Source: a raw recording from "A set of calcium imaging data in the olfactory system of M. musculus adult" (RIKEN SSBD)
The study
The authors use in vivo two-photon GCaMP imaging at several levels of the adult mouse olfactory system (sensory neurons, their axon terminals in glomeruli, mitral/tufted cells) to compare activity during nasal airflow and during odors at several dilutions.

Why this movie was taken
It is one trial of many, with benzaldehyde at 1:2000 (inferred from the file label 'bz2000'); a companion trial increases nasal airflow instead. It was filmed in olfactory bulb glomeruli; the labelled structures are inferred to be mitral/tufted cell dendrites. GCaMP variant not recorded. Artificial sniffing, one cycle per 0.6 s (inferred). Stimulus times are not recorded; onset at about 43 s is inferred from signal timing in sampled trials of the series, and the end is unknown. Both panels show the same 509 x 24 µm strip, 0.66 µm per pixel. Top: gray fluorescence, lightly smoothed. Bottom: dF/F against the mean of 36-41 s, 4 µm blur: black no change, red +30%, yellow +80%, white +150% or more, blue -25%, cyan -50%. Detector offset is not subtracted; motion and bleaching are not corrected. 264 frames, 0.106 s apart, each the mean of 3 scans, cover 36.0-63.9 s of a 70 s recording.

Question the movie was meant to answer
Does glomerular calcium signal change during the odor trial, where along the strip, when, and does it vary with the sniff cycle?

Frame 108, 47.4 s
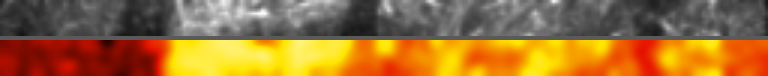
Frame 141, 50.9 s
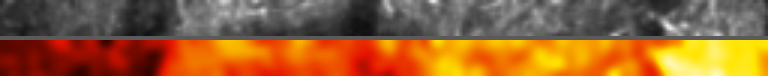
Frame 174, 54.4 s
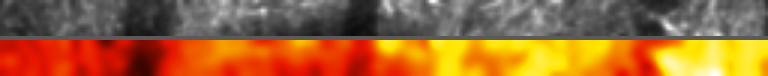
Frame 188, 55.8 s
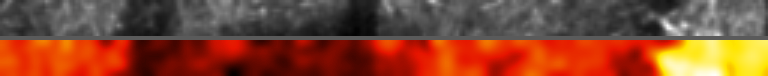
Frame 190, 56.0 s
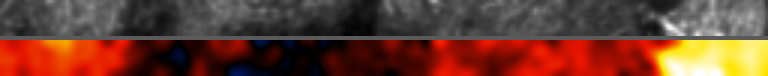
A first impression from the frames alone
Neighbouring glomeruli pulse at nearly opposite sniff phases. Seen: during the odor, far-end calcium crests about 0.25 s after the two early patches in a 0.6 s cycle. At 47.4, 50.9 and 54.4 s the far end is high while the central patch is low, and at 51.1 and 53.5 s this reverses. Known: mitral and tufted cells tile the sniff cycle with diverse latencies. Inference: the odor seems to recruit this glomerulus in a different phase slot, because it had no airflow rhythm before. Candidates are slower receptor input, sniff-paced inhibition from the active neighbours, or excitation as that inhibition lifts. Opposite phases within one strip argue against a shared brightness artefact.

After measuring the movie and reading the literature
One odor-activated glomerulus pulses late in the sniff
In one recording of a mouse smelling benzaldehyde, one patch of its olfactory bulb, probably a single glomerulus, pulsed about 0.22 s later than two active neighbours in all 16 sniffs measured; why it is late was not tested.

First, the limits: one odor trial, no repeat, no receptor-terminal imaging, no drug, no other dilution and no sniff trace. The timing is seen; its cause is untested.

A mouse under artificial sniffing receives benzaldehyde while dendrites, inferred to be mitral/tufted, are filmed in a row of glomeruli. Before odor, two neighbouring patches follow the 0.6 s airflow rhythm; the far end has no detectable rhythm. In the only other movie, stronger airflow drives the two patches but not the far end.

During odor the far end pulses later than both neighbours in 16 of 16 cycles, by 0.217 s and 0.241 s. That is 130-145 degrees: well separated, not fully opposite. All five named frames are correct, both flanks are delayed, and phase steps at the dark gap. The lag survives splitting by frame, time and strip half. Lateral motion, averaging, blur and excerpting do not plausibly produce it; focus motion is excluded only indirectly.

Why late? Three measurements favour slower odor-driven excitation: half-rise at the one odor onset came at 43.77, 43.91 and 43.98 s; lag behind the first patch stayed 0.20-0.24 s as that patch lost about two thirds of its signal; and after odor the far end stayed late in 10 of 11 cycles. Several measurements count against it or are inconclusive. The onset delay behind the central patch was only 0.07 s. The post-odor lag relative to the first patch held in 8 of 11 cycles, with an interval spanning zero. The early post-odor rhythm without one large event did not exceed other frequencies. The far end regrew as the first patch declined, and a negative relation to the preceding cycle was suggestive but not significant. I therefore give slower excitation about 60% and inhibition about 28%.

Glomerulus-specific sniff lags are known. The nearest paper opened shows neighbouring glomeruli lagging one another on each sniff in glutamate signals; others show wide mitral/tufted latency diversity and suppression of late glomeruli. The probable source, Iwata et al. 2017, could not be opened; its title and the file name suggest phase is its main measurement. What remains new is one example.

A separate lead: the central patch is late in 0 of 16 cycles during odor but 11 of 11 afterwards. The signal is weak, incoherent in its left part and correlated with the far end, so a shared signal is not excluded. Repeats at several dilutions with a sniff trace would decide.

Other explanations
(a) Sniff-paced inhibition, or rebound from it, by active neighbours: about 28%. For: far-end mean falls to about 1.05 around 47 s (3 s windows), then climbs to about 1.9 as P1 declines; weak negative relation to the neighbours' preceding cycle (rho -0.49 and -0.50, p 0.066 and 0.058, n = 15, not significant); lateral inhibition lasting over 180 ms reported; onset lag behind P2 smaller than the steady lag. Against: late relative to P1 in the first cycle (1 onset); lag constant as P1 falls; late timing in 10 of 11 cycles after odor; same-cycle amplitudes unrelated (rho -0.09 and -0.16, n = 16).
(b) Different mix of tufted and mitral tufts: about 8%. They prefer different sniff phases; cell types cannot be told apart here.
(c) Motion, shared brightness or scan timing: under 2%. Lateral motion far too small; airflow trial shows no far-end pulse; a shared artefact would not reverse at the gap. Focus shifts are only excluded indirectly, by the airflow trial.
(d) Saturation or indicator kinetics: about 2%. Clipping rare; both flanks delayed.

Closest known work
Nearest: PMC8059884 (passages opened). Glutamate imaging on mitral/tufted dendrites; glomeruli in one field lag one another on each sniff, onset latencies span 127 ms awake, receptor neurons a major source. Same: consistent glomerulus-specific lag in single trials. Differs: glutamate not calcium, smaller awake spread, no airflow-only comparison in the passages read. Left as new: one calcium example with a 0.22 s lag in a region lacking a detectable airflow rhythm.
PMC6597857 (passages opened): artificial inhalation, GCaMP6f in mitral/tufted cells; latency diversity beyond input diversity, feedforward inhibition implicated. Differs: single inhalations at 0.25 Hz.
PMC12236928 (passages opened): benzaldehyde among the odors; glomeruli ranked by latency; early ones suppress output of late ones for over 180 ms. Differs: onset latency, not steady phase.
PMC7378796 (passages opened): tufted and mitral cells lock to different sniff phases; cites Iwata 2017.
PMC6397951 (not opened, abstract opening only): glomerulus-specific onset latencies in juxtaglomerular cells.

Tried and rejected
Lateral motion: rejected by regional registration with a known-shift control. Longer burst instead of delay: rejected, both flanks shift. Sampling or region choice: lag survives frame and strip splits. P1 strength setting the lag: no change in lag as P1 declines, no same-cycle amplitude relation. Far-end rhythm hidden before odor or under increased airflow: not found by a fit that detects P1 at signal/noise 12-13 before the stimulus. Post-odor lag relative to P1 alone was not decisive, so absolute sniff-clock timing was added. First registration attempt failed on a library argument and was replaced.

